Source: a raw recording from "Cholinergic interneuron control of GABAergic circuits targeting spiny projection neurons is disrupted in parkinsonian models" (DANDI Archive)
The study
The authors ask how cholinergic interneurons, which release acetylcholine, act on GABAergic interneurons that regulate spiny projection neurons, and compare healthy mice with Parkinson's models. In this part, electrically evoked acetylcholine release is imaged in 280 µm sagittal brain slices.

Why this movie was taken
It is one of many repeated trials in fields from control and Parkinson's-model mice, collected to compare release between groups. This one is from a Parkinson's-model mouse (keywords: dopamine depletion; mouse 1, slice 1, field 1, trial 2); any drug in this trial is not clear from the record. Two-photon imaging (920 nm) of GRAB-ACh3.0, a membrane sensor that brightens on binding extracellular acetylcholine. Left: fluorescence, fixed contrast. Right: dF/F against the 3 s before the pulse, -20% (black) to +150% (white). The disc is 50 µm across; black corners and central dot are unscanned. 233 frames, about 51 ms apart, 0 to 11.92 s. One electrical pulse is logged at 4.95 s, from a bipolar electrode outside the field. Frames are smoothed over three frames and in space; fine flicker is photon noise; motion and bleaching are uncorrected. No structures are labelled.

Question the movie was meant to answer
Does the sensor signal change around the single pulse and, if so, when, where, by how much and for how long?

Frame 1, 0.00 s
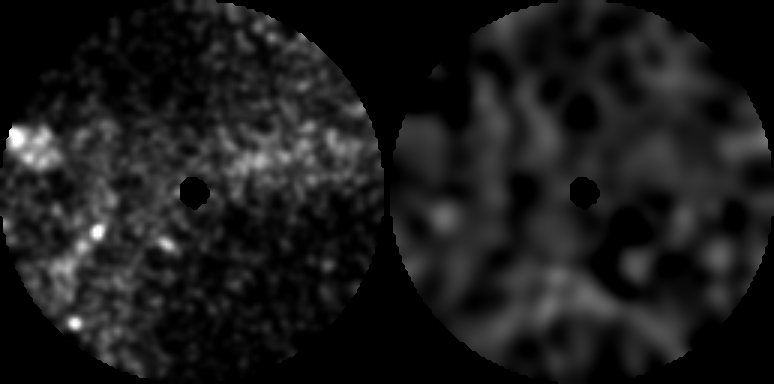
The tissue is striatal neuropil, where cholinergic interneurons, a small fraction of the neurons, spread dense axonal arbors. In healthy striatum they fire tonically, and acetylcholine from their varicosities reaches muscarinic and nicotinic receptors before acetylcholinesterase hydrolyses it, usually within a fraction of a second. GRAB-ACh3.0, built on a muscarinic receptor, sits in the membranes of expressing cells and brightens when acetylcholine binds, so it reports transmitter outside cells rather than firing. The coming pulse should excite cholinergic axons directly, and perhaps other fibres too, testing how much transmitter this dopamine-depleted slice releases and how quickly it clears. Dopamine normally restrains these interneurons through D2 receptors, so its loss could alter release, but one trial cannot show that.

The slice is now unstimulated, about 5 s before the pulse. Sensor-bearing membrane is uneven: a diffuse band of neuropil, a bright patch at one edge, and a few puncta, some strung along what is probably a thin process. The dim areas may be somata, fibre bundles or poorly expressing tissue. The dF/F map is mostly near baseline with weak, scattered patches, largest where dim membrane yields few photons, so they are better read as noise than as spontaneous release. Resting brightness reflects expression as well as any ambient acetylcholine.

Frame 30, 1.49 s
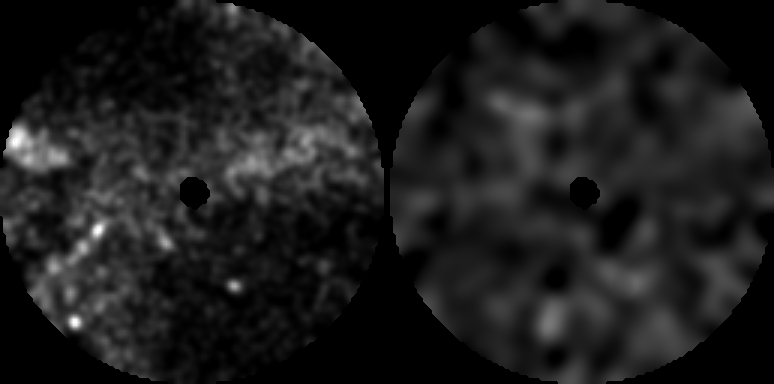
The slice, although unstimulated, probably makes one small acetylcholine release of its own. From about 1.28 to 1.44 s the neuropil at the middle of the sensor-rich band brightens by roughly 25-30% in both raw fluorescence and dF/F, across a patch some 12-16 µm wide, and is back near baseline by 1.49 s. It rises within about two frames, holds its place, falls over about 0.15 s, and lies where photons are plentiful, so it behaves like transmitter rather than noise. The puncta and edge patch do not brighten with it, which argues against a change in laser power or a shift of the tissue. Cholinergic interneurons can fire without excitatory input in vitro (PMC8878708), and activating a single one in a slice gives a detectable GRAB-ACh3.0 signal (PMC10611775), so spontaneous firing of one or a few axons is the likeliest source, though nothing here identifies the cell.

The weaker dF/F patches over dim membrane move within about a quarter of a second and read as photon noise. A small spot in the dim region comes and goes near the noise level and is probably a faint bit of labelled membrane.

Steady tonic release would still be hidden in the baseline, and single-varicosity events could be too small to see. Sensor-rich tissue starts about 3% above its later reference level, as slight bleaching would produce.

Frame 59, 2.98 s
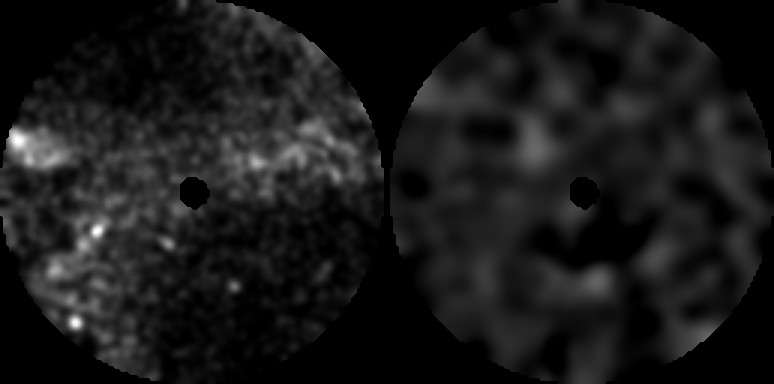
The slice is still at rest, with no acetylcholine transient above the noise. The broad dark dF/F patch in the sensor-poor region at 2.98 s was not there a quarter of a second earlier, so it is better read as photon noise over dim membrane than as a local fall in acetylcholine.

The neuropil band, edge patch and puncta stay in place, so the tissue is not visibly drifting. The small spot in the dim region returns at the same position, which supports labelled membrane over a release site. None of these structures shows a sustained rise in dF/F.

There is also no field-wide rise of the kind that synchronous firing of many cholinergic axons would probably cause. Unsynchronised pacemaking could continue unseen, its average contribution hidden in the baseline. From about 1.95 s the frames fall inside the dF/F reference window, so an average near zero is now partly built in, and steady tonic acetylcholine cannot be judged from it.

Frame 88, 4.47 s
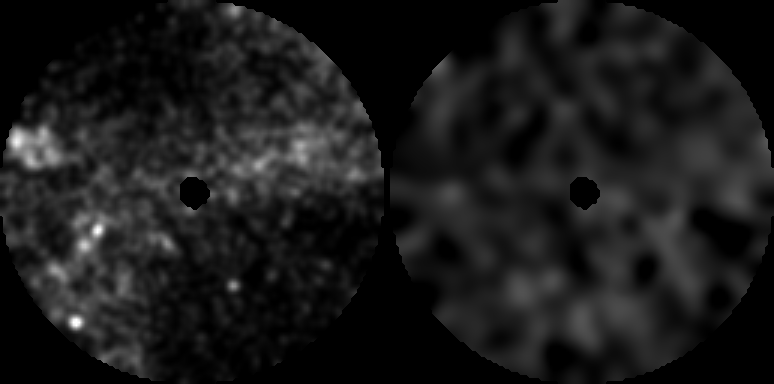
The slice remains at rest about half a second before the pulse, with no acetylcholine transient that stands out from the noise. The dark dF/F patch in the sensor-poor region shrinks by 3.24 s and is gone by 3.49 s. Other dark and light patches then come and go across the same dim tissue, as expected where few photons make the ratio unstable. A brief local fall in acetylcholine there cannot be strictly excluded, but nothing supports one.

The small spot in that region is now visible throughout, so it is a stable bit of labelled membrane. One punctum near the thin process looks brighter at 3.49 and 3.96 s but dimmer between, without a matching dF/F rise, so it does not qualify as a release event.

The neuropil band and edge patch hold their places, leaving a steady background for the evoked response. Any synchronous release from cholinergic axons should now stand out, while tonic release remains hidden in the baseline.

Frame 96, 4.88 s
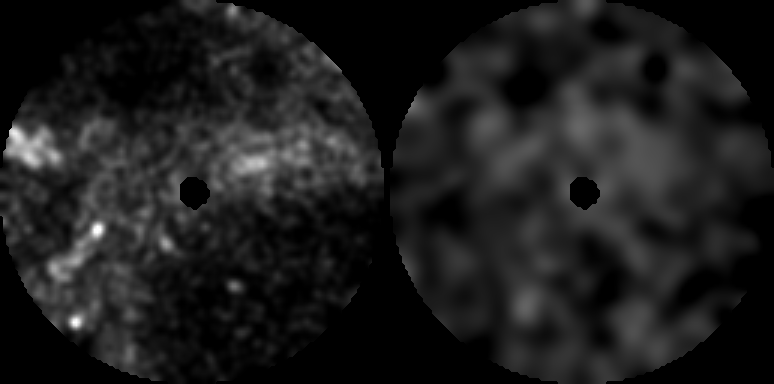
The slice is still in its last unstimulated moments, and until 4.83 s the sensor shows no acetylcholine transient above the noise. The strongest dF/F patch, in the sensor-poor region at 4.62 to 4.68 s, fades within about 0.1 s, little longer than the three-frame smoothing, so it still reads as photon noise.

At 4.88 s the sensor-rich neuropil band brightens by about 15-20% in both raw fluorescence and dF/F, mostly in the inner part of the field. This is no larger than the small event at about 1.3 s, so size alone does not mark it as evoked. It precedes the logged pulse by about 70 ms and should not be read as release before stimulation. Smoothing mixes in the next frame, whose scan spans the pulse, so the earliest evoked acetylcholine could leak backward into this one. Another spontaneous release remains possible. A continued rise over the same neuropil would favour evoked release from cholinergic axons.

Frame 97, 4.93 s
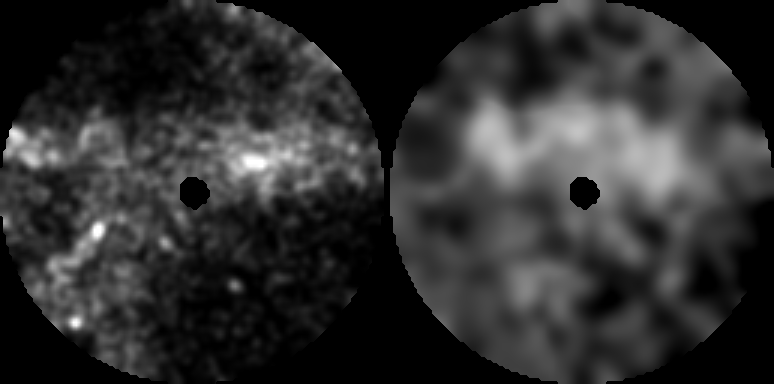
The slice is now releasing acetylcholine: the neuropil band brightens together across its inner part, in raw fluorescence and in dF/F, which goes from roughly 30% to about 80-110% in its strongest parts. The rise continues over the same neuropil as the faint brightening at 4.88 s, which supports reading that frame as evoked signal leaking backward through the smoothing.

The rise is much weaker toward the rim of the field (under 20%), whatever the tissue there. That probably reflects scan order: the rim seems to be scanned just before the pulse and the inner field just after it, so this edge should not be read as a boundary of release. It also places the onset within this frame, as the logged time predicts.

Where band and other sensor-bearing neuropil lie equally far out, the band still rises two to three times as much, so release or local acetylcholine is probably greater there. Near-simultaneous brightening over tens of micrometres suggests many cholinergic varicosities releasing together, probably because the pulse fired their axons directly, rather than transmitter diffusing from one site. The edge patch and some puncta lie far out, so their small gain here says little yet.

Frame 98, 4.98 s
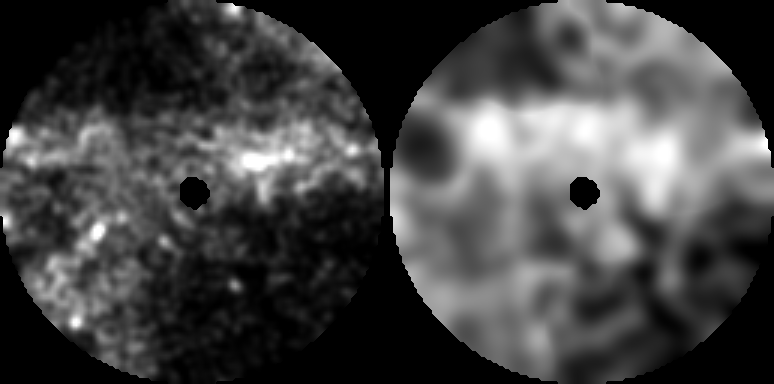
The slice's acetylcholine signal is still climbing and is now visible in most sensor-bearing tissue. The neuropil band averages about 110% dF/F, with its strongest tenth near 140% or more; only a few percent of it reaches the display ceiling, so just the hottest spots have an unreadable peak. Neuropil around the puncta and on the far side of the band reaches roughly 55-65%. Its apparent spread toward the rim is probably not acetylcholine travelling, because this is the first scan in which the rim is seen after the pulse.

The band's hot spots grow in place and no front can be followed outward, which favours many varicosities releasing together, with transmitter overlapping between them. The climb over about 100 ms probably combines acetylcholine build-up, sensor binding and the three-frame smoothing, so release itself may have been much briefer.

The edge patch stays near baseline although neuropil around it brightens. That favours light from internal sensor or autofluorescence over a local lack of acetylcholine. The sensor-poor region remains patchy, and with so few photons its acetylcholine level cannot be judged.

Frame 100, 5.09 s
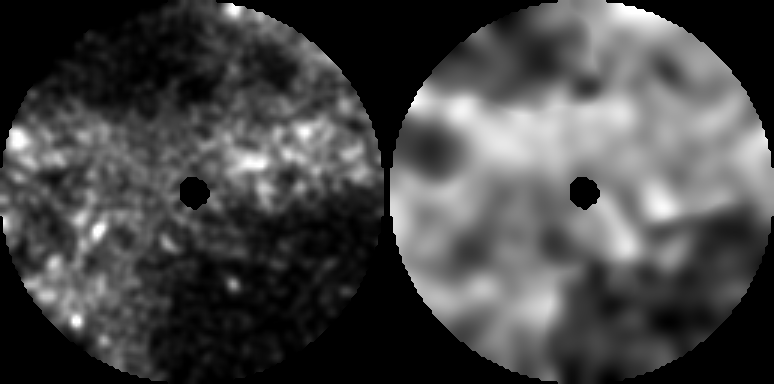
Acetylcholine release appears to have passed its peak: the band holds at about 110% dF/F on average at 5.04 s, then eases to about 90% at 5.09 s. Neuropil around the puncta and on the band's far side also tops out at 5.04 s, near 70-80%, and eases to about 60-75%; only tissue bordering the edge patch is still rising.

The response has become more even, the band exceeding other sensor-bearing neuropil at matched distance from the centre by about 1.4-fold, against 1.7-fold at 4.98 s. A brief synchronous burst, followed by acetylcholine diffusing between varicosities, would fit; slower sensor binding where acetylcholine is less concentrated could do the same. Two spots bordering the sensor-poor region are still bright, but dim membrane there makes their late timing uncertain.

The non-responding area in the dF/F map is the edge patch itself, bright tissue about 5 by 7 µm that gains only about 10% while neuropil around it roughly doubles. It may hold internal sensor or autofluorescence, perhaps in part of a cell. The puncta also gain less than the neuropil between them. The sensor-poor region shows little coherent rise.

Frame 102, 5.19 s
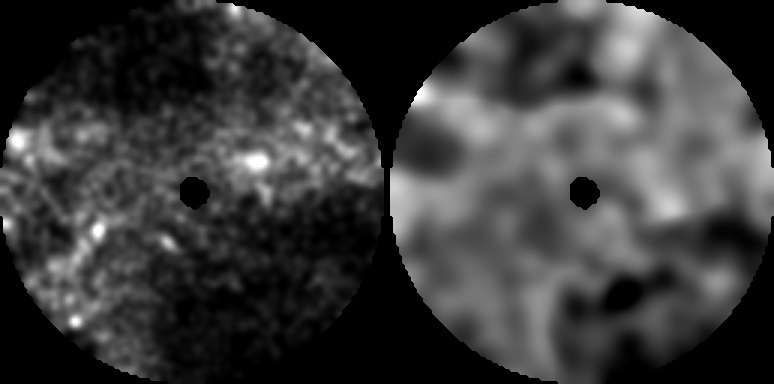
The slice is now clearing acetylcholine faster than it releases it: the neuropil band falls in step across most of its length, from about 90% dF/F on average at 5.09 s to about 65% at 5.19 s. Neuropil around the puncta falls in the same proportion, from about 60% to about 40%, so the band keeps its roughly 1.4-fold lead. The absolute differences shrink, but this gives no sign of acetylcholine redistributing between the two. The band fades in place with no outward-moving front, which fits a brief burst ended by acetylcholinesterase and diffusion, though this movie cannot separate the two. Sensor unbinding probably slows the visible decay, so free acetylcholine may be falling faster than the signal.

Of the two late spots bordering the sensor-poor region, one fades toward its surroundings and the other dims, so neither looks like a site of prolonged release. The edge patch still responds little. The black dF/F hole in the sensor-poor region coincides with the small labelled spot fading from view, which reflects noise or a slight focus shift more plausibly than lost acetylcholine.

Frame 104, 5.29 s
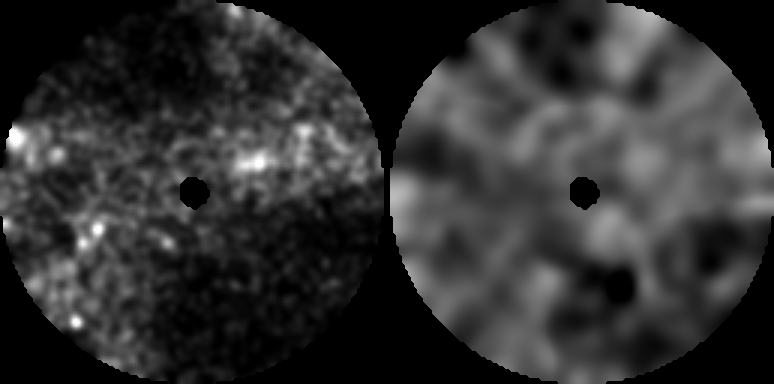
The slice keeps clearing acetylcholine: the neuropil band falls to about 45% dF/F on average (roughly 30-65% across it) within 0.1 s, and neuropil around the puncta drops to about 30%. The signal fades in place over most sensor-bearing tissue, with no second rise, so nothing here suggests a further burst of synchronous release. The band has lost at least half its peak about 0.3 s after the pulse. That fits acetylcholinesterase and diffusion outpacing any continuing release, with sensor unbinding probably stretching the visible decay.

The edge patch returns to about baseline, so its slight earlier gain may have come from surrounding neuropil. A patch bordering the sensor-poor region stays near 60-70% while the band falls. Lingering acetylcholine is possible there, but dim membrane makes noise as likely. The black hole nearby persists with the labelled spot still absent, which leans toward a small focus shift over brief noise.

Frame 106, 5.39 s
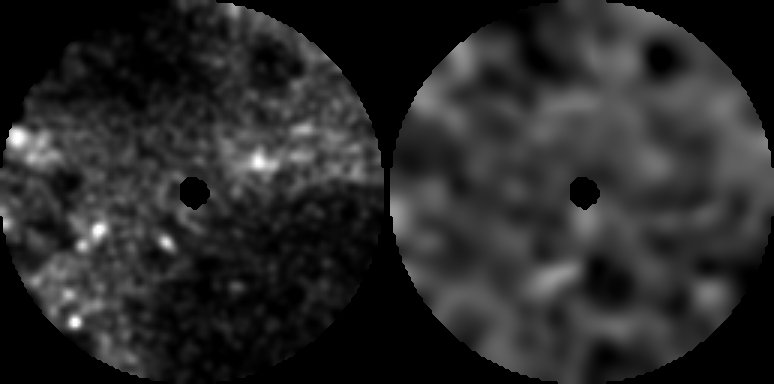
The slice is still clearing acetylcholine, more slowly in absolute terms: the neuropil band eases from roughly 40-60% to about 25-45% dF/F, and neuropil around the puncta to about 20-35%. A shrinking drop as the signal gets smaller would fit roughly exponential removal by acetylcholinesterase and diffusion, blurred by sensor unbinding. Much of the field's earlier contrast has gone, but sensor-rich tissue remains above baseline about 0.4 s after the pulse. This residue could be remaining acetylcholine or slow unbinding.

The patch bordering the sensor-poor region fades over these 0.1 s, leaving a small remnant, so prolonged release there is unlikely. A new streak near the puncta and a spot in the sensor-poor region brighten without clear raw counterparts, so both read as noise.

The labelled spot faintly reappears as the nearby dark hole softens, so my lean toward a focus shift now looks too strong; photon noise is at least as likely.

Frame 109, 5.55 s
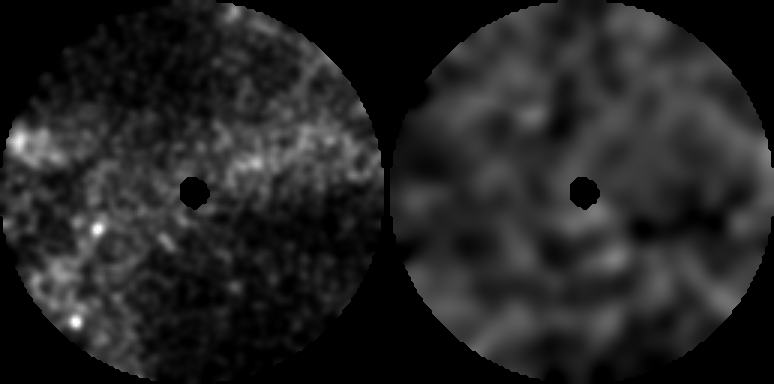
The slice has cleared most of the evoked acetylcholine and is now in a slow tail: the neuropil band eases only from roughly 25-30% to about 18% dF/F over 0.15 s, and neuropil around the puncta is similarly low. The decline follows the same roughly exponential course as before, with a time constant near 0.3 s, so removal continues without a distinct second phase. The band still stands slightly above baseline about 0.6 s after the pulse. Sensor unbinding or a little remaining acetylcholine could account for this, and nothing shows renewed synchronous release.

The band's brightest spot loses its evoked glow by 5.50 s but remains a little above its resting brightness, so it is following clearance rather than leaving focus. The punctum on the thin process dims below its resting brightness by 5.55 s; with the tissue as a whole in place, slight local movement or noise is the likelier cause. A dark dF/F strip forms where the band meets the sensor-poor region, but it lies over dim membrane and its raw brightness is no lower than at rest, so it is not evidence that acetylcholine fell below its resting level there.

The brighter patches bordering the sensor-poor region change shape from frame to frame, so they are not convincing sites of lingering release.

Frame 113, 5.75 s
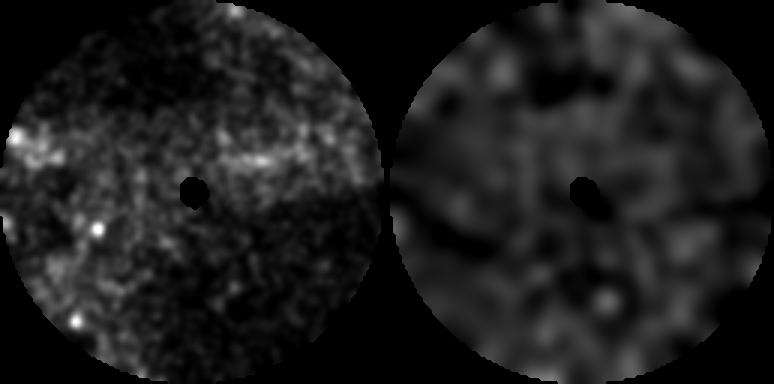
The slice is nearing the end of clearance: the neuropil band eases to about 10% dF/F over 0.2 s, and neuropil around the puncta has nearly reached baseline. Sensor-rich tissue now stands only slightly above rest, about 0.8 s after the pulse. The slowing decline would fit a little remaining acetylcholine or lingering sensor unbinding, and no synchronous second rise appears.

The dark strip along the band's lower-signal border breaks into islands by 5.65-5.70 s and is largely gone by 5.75 s, as expected of noise over dim membrane. The band's brightest spot flickers slightly above its resting brightness, within its usual scatter. The punctum on the thin process stays dim while two others stay put, so a lasting shift of the whole tissue is unlikely; brief local movement or noise remains possible.

One patch bordering the sensor-poor region holds its place until 5.70 s and then fades. Lingering acetylcholine is possible there, but with so few photons, smoothed noise is at least as likely.

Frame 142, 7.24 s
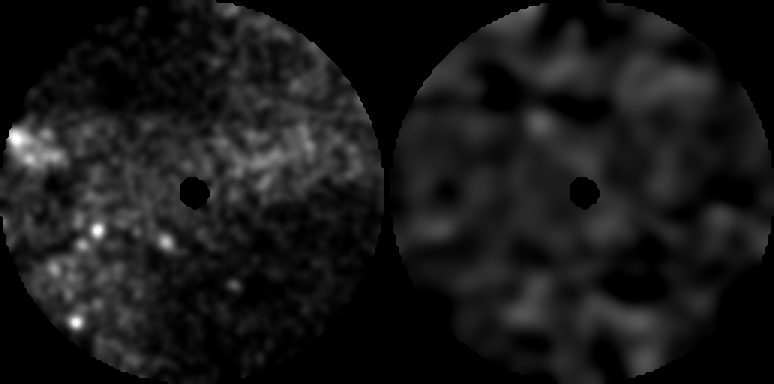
The slice has returned to rest: dF/F in the neuropil band slips from about 10% to a few percent by 5.9 s and cannot be told from baseline by about 6.0 s, where it stays to 7.24 s. Acetylcholinesterase and diffusion have probably removed the evoked acetylcholine, with sensor unbinding finishing the tail, so the visible response lasted roughly 1 s after one pulse. No field-wide second rise appears, so nothing suggests rebound release from the cholinergic axons. The band ends 1-2% below its reference level, but this continues the slow downward drift present before the pulse. It is therefore better read as bleaching than as an undershoot, although a small fall in ambient acetylcholine, as a pause in interneuron firing might cause, could hide in it.

The punctum that had faded near the thin process is clear again from about 6.2 s, without a matching lasting dF/F gain. A labelled structure returning to focus, or noise, explains this better than release. Patches over sensor-poor tissue keep changing place, as photon noise would.

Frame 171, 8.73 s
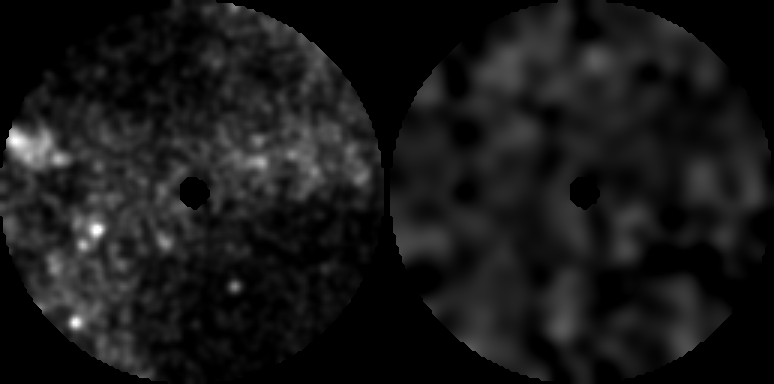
The slice stays at rest, with no second acetylcholine transient above the noise up to about 3.8 s after the pulse. dF/F in the neuropil band remains near baseline, so the cholinergic axons show no sign of delayed synchronous release, and no lasting deficit of acetylcholine is detectable. Individual interneurons may have resumed unsynchronised firing, but the sensor's level cannot show this, and slow bleaching could mask a small change.

The brightest dF/F patch, in sensor-poor tissue at 7.76 s, has no clear counterpart in raw fluorescence and is gone by 8.02 s. A brief local release cannot be excluded, but noise over dim membrane is likelier.

The punctum near the thin process fades and returns more than once while the tissue rests, so its earlier disappearance is weaker evidence for a distinct shift after the pulse than I suggested; ordinary jitter or photon noise could explain it. The small spot in the dim region keeps its position, consistent with labelled membrane.

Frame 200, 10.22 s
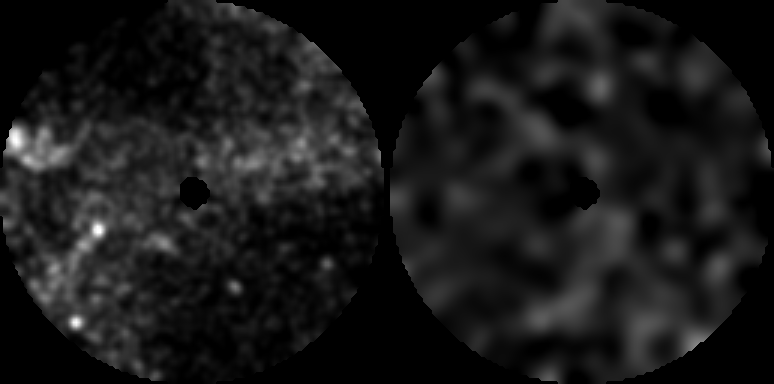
The slice remains at rest, with no second acetylcholine transient above the noise up to about 5.3 s after the pulse. dF/F in the neuropil band stays close to its pre-pulse level, so the single pulse leaves no detectable lasting change in extracellular acetylcholine, though slow bleaching could still offset a small one.

A faint dF/F streak follows the band's border with the sensor-poor region at 9.71 s and is gone by 9.97 s. Because it lies where sensor expression changes steeply, slight movement or noise explains it better than axons releasing along that line. The other patches change place over dim membrane, as before.

The thin process beside the puncta shows as a nearly continuous line at 9.71 and 10.22 s, without a matching dF/F gain. This strengthens the reading of a labelled neurite, with one punctum probably a swelling on it, whose visibility varies with focus or photon noise rather than with acetylcholine.

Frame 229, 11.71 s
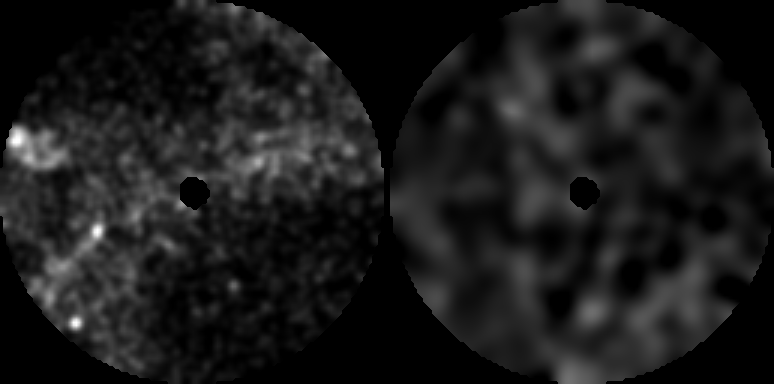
The slice stays at rest to 11.71 s, with no further acetylcholine transient above the noise almost 7 s after the pulse. The neuropil band remains near its pre-pulse dF/F, so the cholinergic axons show no delayed synchronous release, though unsynchronised firing would mostly be invisible.

A short labelled segment between the thin process and the sensor-poor region sharpens to a spot at 10.74 s, looks elongated to 11.20 s, then fades. It has no clear matching dF/F gain, so a neurite fragment varying with focus or noise is likelier than a releasing varicosity. A dark dF/F patch in nearby dim tissue appears at 11.00 and 11.46 s but is gone at 11.20 and 11.71 s, as expected where photons are few.

Overall, one pulse evoked one widespread, transient rise in acetylcholine that was largely cleared within about 0.6 s and gone by about 1 s; the only other likely release was the small local event at about 1.3 s. This dopamine-depleted slice can therefore still release and clear acetylcholine; whether it does so abnormally needs control fields.

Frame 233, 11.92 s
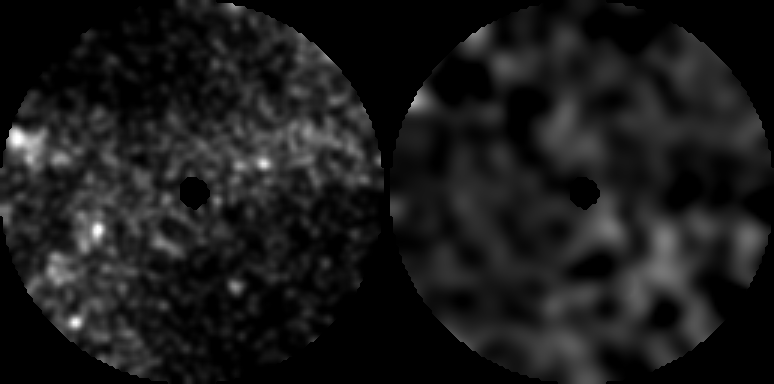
The slice ends the recording at rest, with no second acetylcholine transient above the noise about 7 s after the pulse. The neuropil band stays near its pre-pulse dF/F, so the cholinergic axons show no late synchronous release.

Patches in the sensor-poor region strengthen from 11.82 to 11.92 s, but they change shape over dim membrane while the photon-rich band does not rise. Noise is likelier than local release, especially as the last frame has no following frame to smooth with and looks grainier throughout. The same graininess probably explains the broken thin process and a new bright spot in the band, which has no matching dF/F gain.

The short segment I described as fading is a clear spot again at 11.77-11.87 s, still without a matching dF/F gain, which supports a fixed labelled fragment whose visibility varies. A later response, beyond the recording, cannot be excluded.

